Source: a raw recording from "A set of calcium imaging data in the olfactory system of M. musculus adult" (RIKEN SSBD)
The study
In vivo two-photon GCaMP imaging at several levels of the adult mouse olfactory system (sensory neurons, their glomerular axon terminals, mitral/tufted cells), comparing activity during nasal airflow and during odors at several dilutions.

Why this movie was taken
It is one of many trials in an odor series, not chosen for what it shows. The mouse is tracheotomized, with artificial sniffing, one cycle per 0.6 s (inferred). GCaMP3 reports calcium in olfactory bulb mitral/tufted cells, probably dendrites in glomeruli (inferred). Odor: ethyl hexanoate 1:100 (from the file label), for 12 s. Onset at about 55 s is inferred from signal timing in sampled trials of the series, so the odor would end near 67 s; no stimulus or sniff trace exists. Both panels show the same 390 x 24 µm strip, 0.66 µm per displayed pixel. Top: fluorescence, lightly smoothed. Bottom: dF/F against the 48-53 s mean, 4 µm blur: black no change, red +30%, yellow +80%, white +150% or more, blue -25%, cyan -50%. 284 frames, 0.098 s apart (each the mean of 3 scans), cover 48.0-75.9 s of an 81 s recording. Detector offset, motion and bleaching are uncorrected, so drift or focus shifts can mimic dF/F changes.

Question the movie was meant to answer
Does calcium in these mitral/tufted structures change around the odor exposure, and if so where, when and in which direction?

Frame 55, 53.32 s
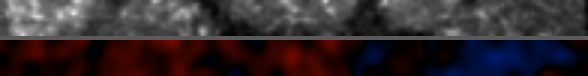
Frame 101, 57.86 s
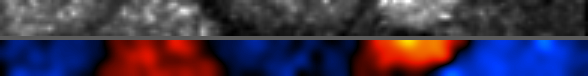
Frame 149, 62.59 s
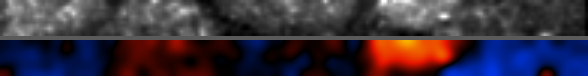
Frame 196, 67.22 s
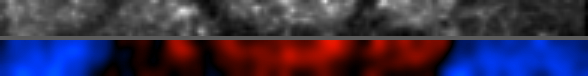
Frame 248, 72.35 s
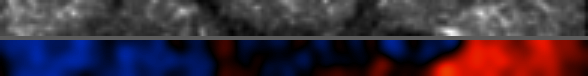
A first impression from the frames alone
Suppression of the farthest tissue starts later and ends later than its neighbour's excitation. Seen: at 55.89 s the excited unit is at its maximum while the adjoining farthest tissue is also raised. By 56.68 s the farthest tissue is clearly below its mean, though the unit has already sagged. At the end the unit is near baseline by about 67.5 s, yet the farthest tissue is still low at 67.91 s and only nears its mean around 68.7-69 s. Inference: suppression does not follow the neighbour's momentary activity, so fast lateral inhibition from that unit is a poor explanation. Slower inhibition (for example GABA-B on sensory terminals), inhibition from glomeruli outside the strip, or reduced or slowly recovering receptor drive fit better. The notes report the opposition but do not use both delays to test its source.

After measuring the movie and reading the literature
Odor silences one patch late, outlasting neighbour's excitation
In a living mouse's smell center, in all four repeats of one odor at one site, a patch of tissue was weakly excited for about two sniffs, then went quiet, and it stayed quiet about a second longer than its strongly excited neighbour stayed active.

No blocker, sensory-axon recording, dilution series or clean-air trial was available, so mechanism is untested. What is seen is a timing pattern in 4 of 4 trials of one odor in one field.

In the main movie the strongly excited unit rises at 55.0 s and the tissue beside it rises too, weakly, for about two sniffs. Only then does that tissue fall, reaching half depth at about 56.5 s. After odor the unit is at baseline by 67.2 s; the tissue half-recovers only at 68.5 s. Across four trials the lags are 1.3-1.6 s at onset and 1.2-1.7 s at offset, and at least 1.08 s after removing an exponential indicator decay of 0.3-1.0 s. The grey panel agrees. Blur, averaging and lateral drift are too small to make these lags; depth of focus was not measurable.

The reader's negative inference holds in a narrow form. Inhibition following the unit quickly does not fit: even with a free floor the fast model gives R2 of 0.21 in the main movie and below zero in the other three. A slow process fits better in all four.

The wider inference, that the unit is not the source, is not established. A plain odor step fits better than the unit's own trace in 4 of 4, and another trial's trace fits about as well as its own, so this recording cannot name the source. Some measurements point back to the unit: their slow traces correlate at -0.92 in the main movie before detrending, detrended correlations are negative in 3 of 4 trials in one window, and later unit offsets go with later recovery (r 0.84-0.92, n = 4). The suppressed tissue also loses its sniff rhythm, so it may sit at a floor that hides tracking and delays recovery.

Because the tissue is excited first, the onset lag is partly the length of its own excitation, not purely an inhibitory delay. The far-left region also turns from excited to suppressed and is lowest after odor in 4 of 4. That suits adapted sensory drive, or slow inhibition from elsewhere. The GABA-B suggestion is weakened: suppression survived GABA-B block in PMC8578712, while fast glutamate blockers abolished it.

Suppressed and biphasic responses are published; the nearest paper opened is PMC8059884. Left as new is only the paired onset and offset lag beside an excited neighbour, and the likely source paper, unread, may already plot it. I judge it a repeatable case of a known kind.

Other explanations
1. Fast inhibition from U alone: 8%. For: adjacency, opposite sign, negative correlations in 3 of 4 (58.5-66.5 s). Against: early co-excitation and both lags 4/4, poor fast fits 4/4.

2. Slow or saturating inhibition, from U or outside the strip: 34%. For: slow fits, offset times covary, F close to a floor, fast glutamate blockers abolished suppression in PMC8578712. Against: an odor step fits better than U in 4/4; off-strip sources unseen.

3. GABA-B on sensory terminals (the reader's example): 8%. Against: mitral/tufted suppression persisted under CGP35348 in PMC8578712. Untested here.

4. Adapted, blocked or receptor-inhibited sensory drive: 40%. For: early excitation, lost sniff rhythm; region A also goes from excited to suppressed and is lowest after odor in 4/4; suppression usually shared by glutamate input in PMC8059884. Against: no sensory data here.

5. GCaMP3 kinetics: 4%. Lags survive tau to 1 s; a linear symmetric indicator is assumed.

6. Odor build-up and wash-out with a higher static threshold in F: 4%. It predicts F recovers before U.

7. Motion, focus, bleaching, processing: 2%.

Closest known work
Nearest, PMC8059884 (opened in passages): same, suppressive mitral/tufted calcium responses, and biphasic (3.5%) or purely suppressive (7.2%) glutamate responses at glomeruli; suppression mostly shared by the glutamate input. Differs: 2-4 s odors; no paired onset and offset lag against an excited neighbour in the passages read. What is left as new is only that paired timing in one field over a 12 s odor.

PMC8578712 (opened): suppressed mitral/tufted tufts under artificial inhalation; suppression survives GABA-B block and is lost with APV+NBQX. No lag comparison in passages read.

PMC11908152 (opened): excited and suppressed glomeruli in one field across concentrations; amplitude-based, attributed to interglomerular inhibition.

PMC4585128 (opened): habituation after 30 s odor attributed to the periphery; measured over minutes.

PMC7335155 (opened): antagonism and inhibitory responses in sensory neurons; mixtures.

PMC3610170, PMC6397952, PMC12236928 (opened in passages): related dynamics, no direct match found.

PMC6367436, PMC4801895 (abstracts only): sparse lateral inhibition; mapped inhibition.

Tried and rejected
Indicator decay as the cause of the lags: rejected for tau 0.3-1.0 s. Edge spill as the sole cause of the early rise: rejected, it is present in the far strip. Lateral drift: rejected.

Withdrawn or weakened after rechecking: (a) 'F does not track U' - mixed signs over one window, negative in 3 of 4 over another, -0.92 raw in the main movie; (b) 'C drops at the first sniff in 4/4' - in trial 20 C was already that low before odor, so 3 of 4; (c) 'F dips when U stops in 3 of 4' - clear in 2 of 4 (whole and far strip), could partly be lost spill; (d) the earlier fixed-floor model (slow R2 0.05-0.55) was too harsh on U: a free floor gives 0.38-0.66. The fast model stays poor, though in the main movie it is positive (0.21).

All models omit F's early excitation and its overshoot.

